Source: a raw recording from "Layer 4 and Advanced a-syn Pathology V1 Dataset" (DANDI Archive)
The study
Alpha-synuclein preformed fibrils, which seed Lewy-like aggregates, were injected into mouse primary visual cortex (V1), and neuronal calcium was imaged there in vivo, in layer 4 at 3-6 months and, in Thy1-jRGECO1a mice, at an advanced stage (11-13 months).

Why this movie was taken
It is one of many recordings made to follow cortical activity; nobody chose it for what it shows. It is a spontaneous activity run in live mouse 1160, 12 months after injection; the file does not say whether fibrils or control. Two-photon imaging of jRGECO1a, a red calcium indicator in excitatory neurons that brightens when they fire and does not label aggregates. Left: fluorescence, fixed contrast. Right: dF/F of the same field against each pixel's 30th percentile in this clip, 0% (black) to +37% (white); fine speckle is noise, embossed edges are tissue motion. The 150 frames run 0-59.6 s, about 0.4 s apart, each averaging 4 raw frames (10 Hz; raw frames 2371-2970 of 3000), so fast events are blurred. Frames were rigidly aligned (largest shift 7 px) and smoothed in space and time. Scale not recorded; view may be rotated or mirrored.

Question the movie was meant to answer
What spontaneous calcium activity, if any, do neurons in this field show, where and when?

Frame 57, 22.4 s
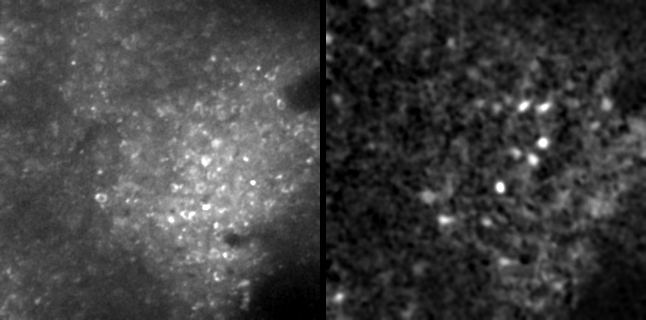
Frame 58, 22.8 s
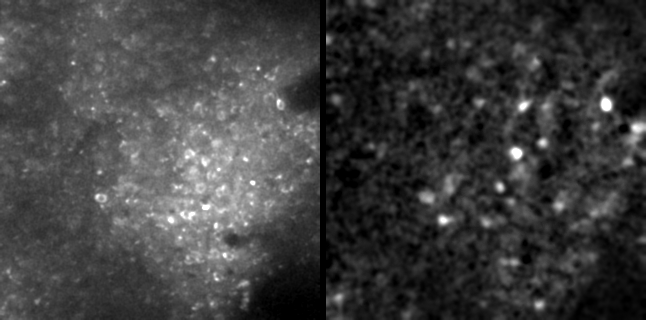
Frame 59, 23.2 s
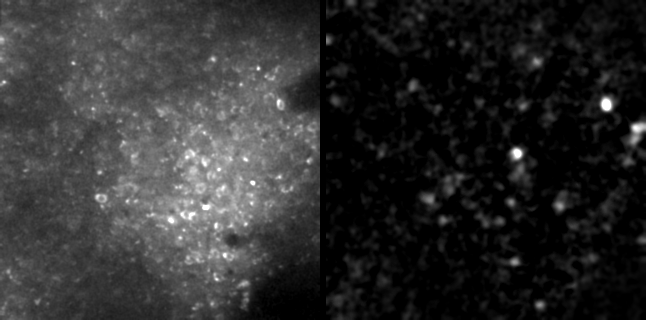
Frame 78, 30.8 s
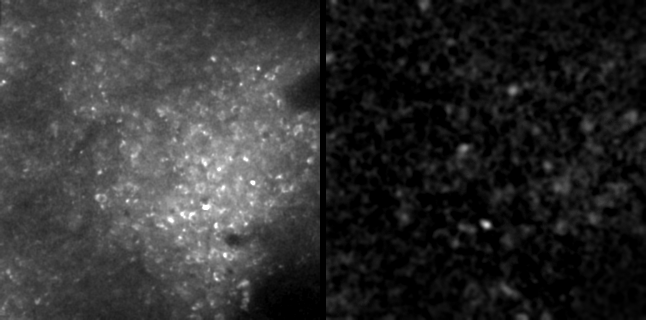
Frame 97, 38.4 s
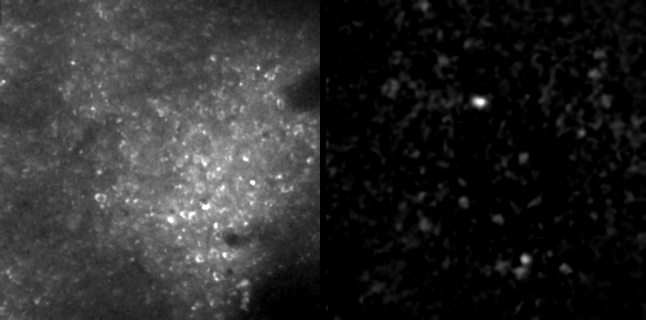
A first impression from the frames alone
Part of the cluster active at 22.0-22.4 s is active together again at 54.4-54.8 s, each time just before a deep silence. Frames: at 22.0-22.4 s an elongated soma, the 7.6 s neuron and a soma toward the small round vessel are bright together. About 32 s later, at 54.4 s, signals at the same three places reappear (the 7.6 s neuron only weakly), and two of them persist at 54.8 s while nearly everything else is dark. Deep silences follow at 23.6-25.2 s and 55.2-55.6 s. Established: small groups of cortical neurons can reactivate together spontaneously. Inference: this may be a recurring ensemble tied to the end of a shared episode. The main rival is optical: both episodes follow tissue movement, so a similar displaced plane could reveal the same out-of-plane cells. Two episodes cannot establish a motif, and the cells were picked out afterwards.

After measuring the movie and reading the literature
The same neurons fire together twice, 32 seconds apart
In one minute of recording from a living mouse's visual cortex, two neurons flashed strongly together twice, 32 seconds apart, each time after tissue movement and before the field dimmed; the repeat is seen, but its cause and any link to the dimming are not shown.

What could not be tested comes first: this field was not found in any other opened movie, most of the raw run was not available, and there is no behaviour record, z-stack or inert fluorophore. The cause of the co-activity is therefore untested, and injection status is unknown.

What is seen is two strong joint events. An elongated soma (A) and a rounder soma (C) fire together at 22.0-22.4 s and again at 54.4-54.8 s, and not at that strength at any other time in the minute. Their shapes match across episodes. The 7.6 s neuron, B, returns only weakly, one frame earlier, and is active too often for this to count for much. The first reader's observation stands, with its own caveat on B.

The repeat is wider than the chosen cells but loose. Of 25 sites active in the first episode, 10 return, against 14 of 200 others; 15 do not return. Among sites quiet in other motion frames the overlap is 3 of 11 against 3 of 120. Distant pairs that recur at least 15 frames apart number 39, against 15.5 expected, but only 11 against 5.5 under stricter motion exclusion, and none of the four other movies with enough events shows an excess. An apparent replication in the same mouse vanished in this test.

The optical rival keeps some weight. The first episode occurs while the image is still distorted, and C rises slightly in several distorted frames. Against it, A never passes z 1.7 in the other motion frames and peaks in the second episode after the image has recovered. Frame averaging and smoothing blur timing by a frame or two but cannot join events 32 s apart; the excerpt chosen leaves only two events.

The link to silence is not supported as a rule. The events precede the two deepest of six dims, which are real loss of tissue signal, but four dims have no such event, and activity before dims is no more alike than at rotated times, here or in two other movies. The 2% shift result was chosen after seeing the events.

Recurring co-active groups in mouse visual cortex are already well documented (PMC8376248, opened), and movement-linked synchrony is raised in a related fibril model (PMC8643497, opened). The record says nothing of ensembles, and no source paper was found. The repeat is real in these pixels; the most likely reading is ordinary, and nothing new is established.

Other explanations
1. Axial displacement reveals the same out-of-plane cells (about 15%). For: episode 1 happens while the image is still distorted (correlation 0.937 at 56 against median 0.965-0.97); C is up slightly at distorted frames (3.5 at 52 and 133, 3.3 at 114) and its cross-validated prediction from the rest of the image is r 0.49 (A 0.36); A and C correlate with image match at -0.28 and -0.36. Against: A never exceeds z 1.7 in the other motion frames; in episode 2 it peaks at 137 when the match has recovered to 0.962; predicted A is 2.0-2.4 and 0.9 against 12-14 and 8.7; residual patterns at 56 and 137 share r 0.04-0.05; members are not over-represented in motion frames 115-117 or 133-134 (4 of 25 each, p 0.6), only weakly at 20-22 (6 of 25, p 0.04).
2. Chance coincidence (about 15%). For: post hoc choice, 2 events, about 15 separated pairs expected by chance. Against: shift test and member overlap.
3. Ensemble tied specifically to the onset of silence (about 5%). For: the 2 events precede the 2 deepest of 6 dims (2% of shifts, post hoc; 7% if any dim counts), and this pair of dims has the highest pre-dim similarity (0.27). Against: 4 of 6 dims lack it; mean pre-dim similarity is no greater than at rotated times (p 0.25 here; 0.33 and 0.91 in two others).
4. Neuropil, display scaling or offset: rejected; surround-subtracted left-panel traces, soma shapes, centre falls 294 to about 263 while the dark corner stays near 36.

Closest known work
Nearest: PMC8376248 (opened at passages; Long-term stability of cortical ensembles, eLife 2021). Same: mouse visual cortex, two-photon, spontaneous co-active groups that recur beyond shuffled data, there over sessions and weeks with locomotion examined. Different: layer 2/3 GCaMP6 mice, many recurrences; no link to dimming in the passages read. Left as new here: nothing established; only the untested timing before the two deepest dims.
PMC8643497 (opened at passages; Brain Commun 2021): striatal fibrils, somatosensory cortex; pairwise correlation raised during whisking, not in stationary epochs. Same disease model and movement-linked synchrony; different region, no recurring ensemble in the passages read.
Not opened, abstract only: PMC7318612 (axial-motion artefacts), PMC4338011 (V1 patterns under anaesthesia), PMC6181368 (Thy1-jRGECO1a mice).

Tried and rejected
Registration of mouse 1160's other fields with flips and rotations: no match. A fixed firing order: E reverses, and 4-frame averaging plus 1-2-1 smoothing limits order to about 0.4-0.8 s. Triplet firing: B is active too often to be diagnostic. A silence script crashed and was redone. Replication of the pair excess in 1160's second run: withdrawn after the separation test. Pre-dim population similarity: null in all three movies.

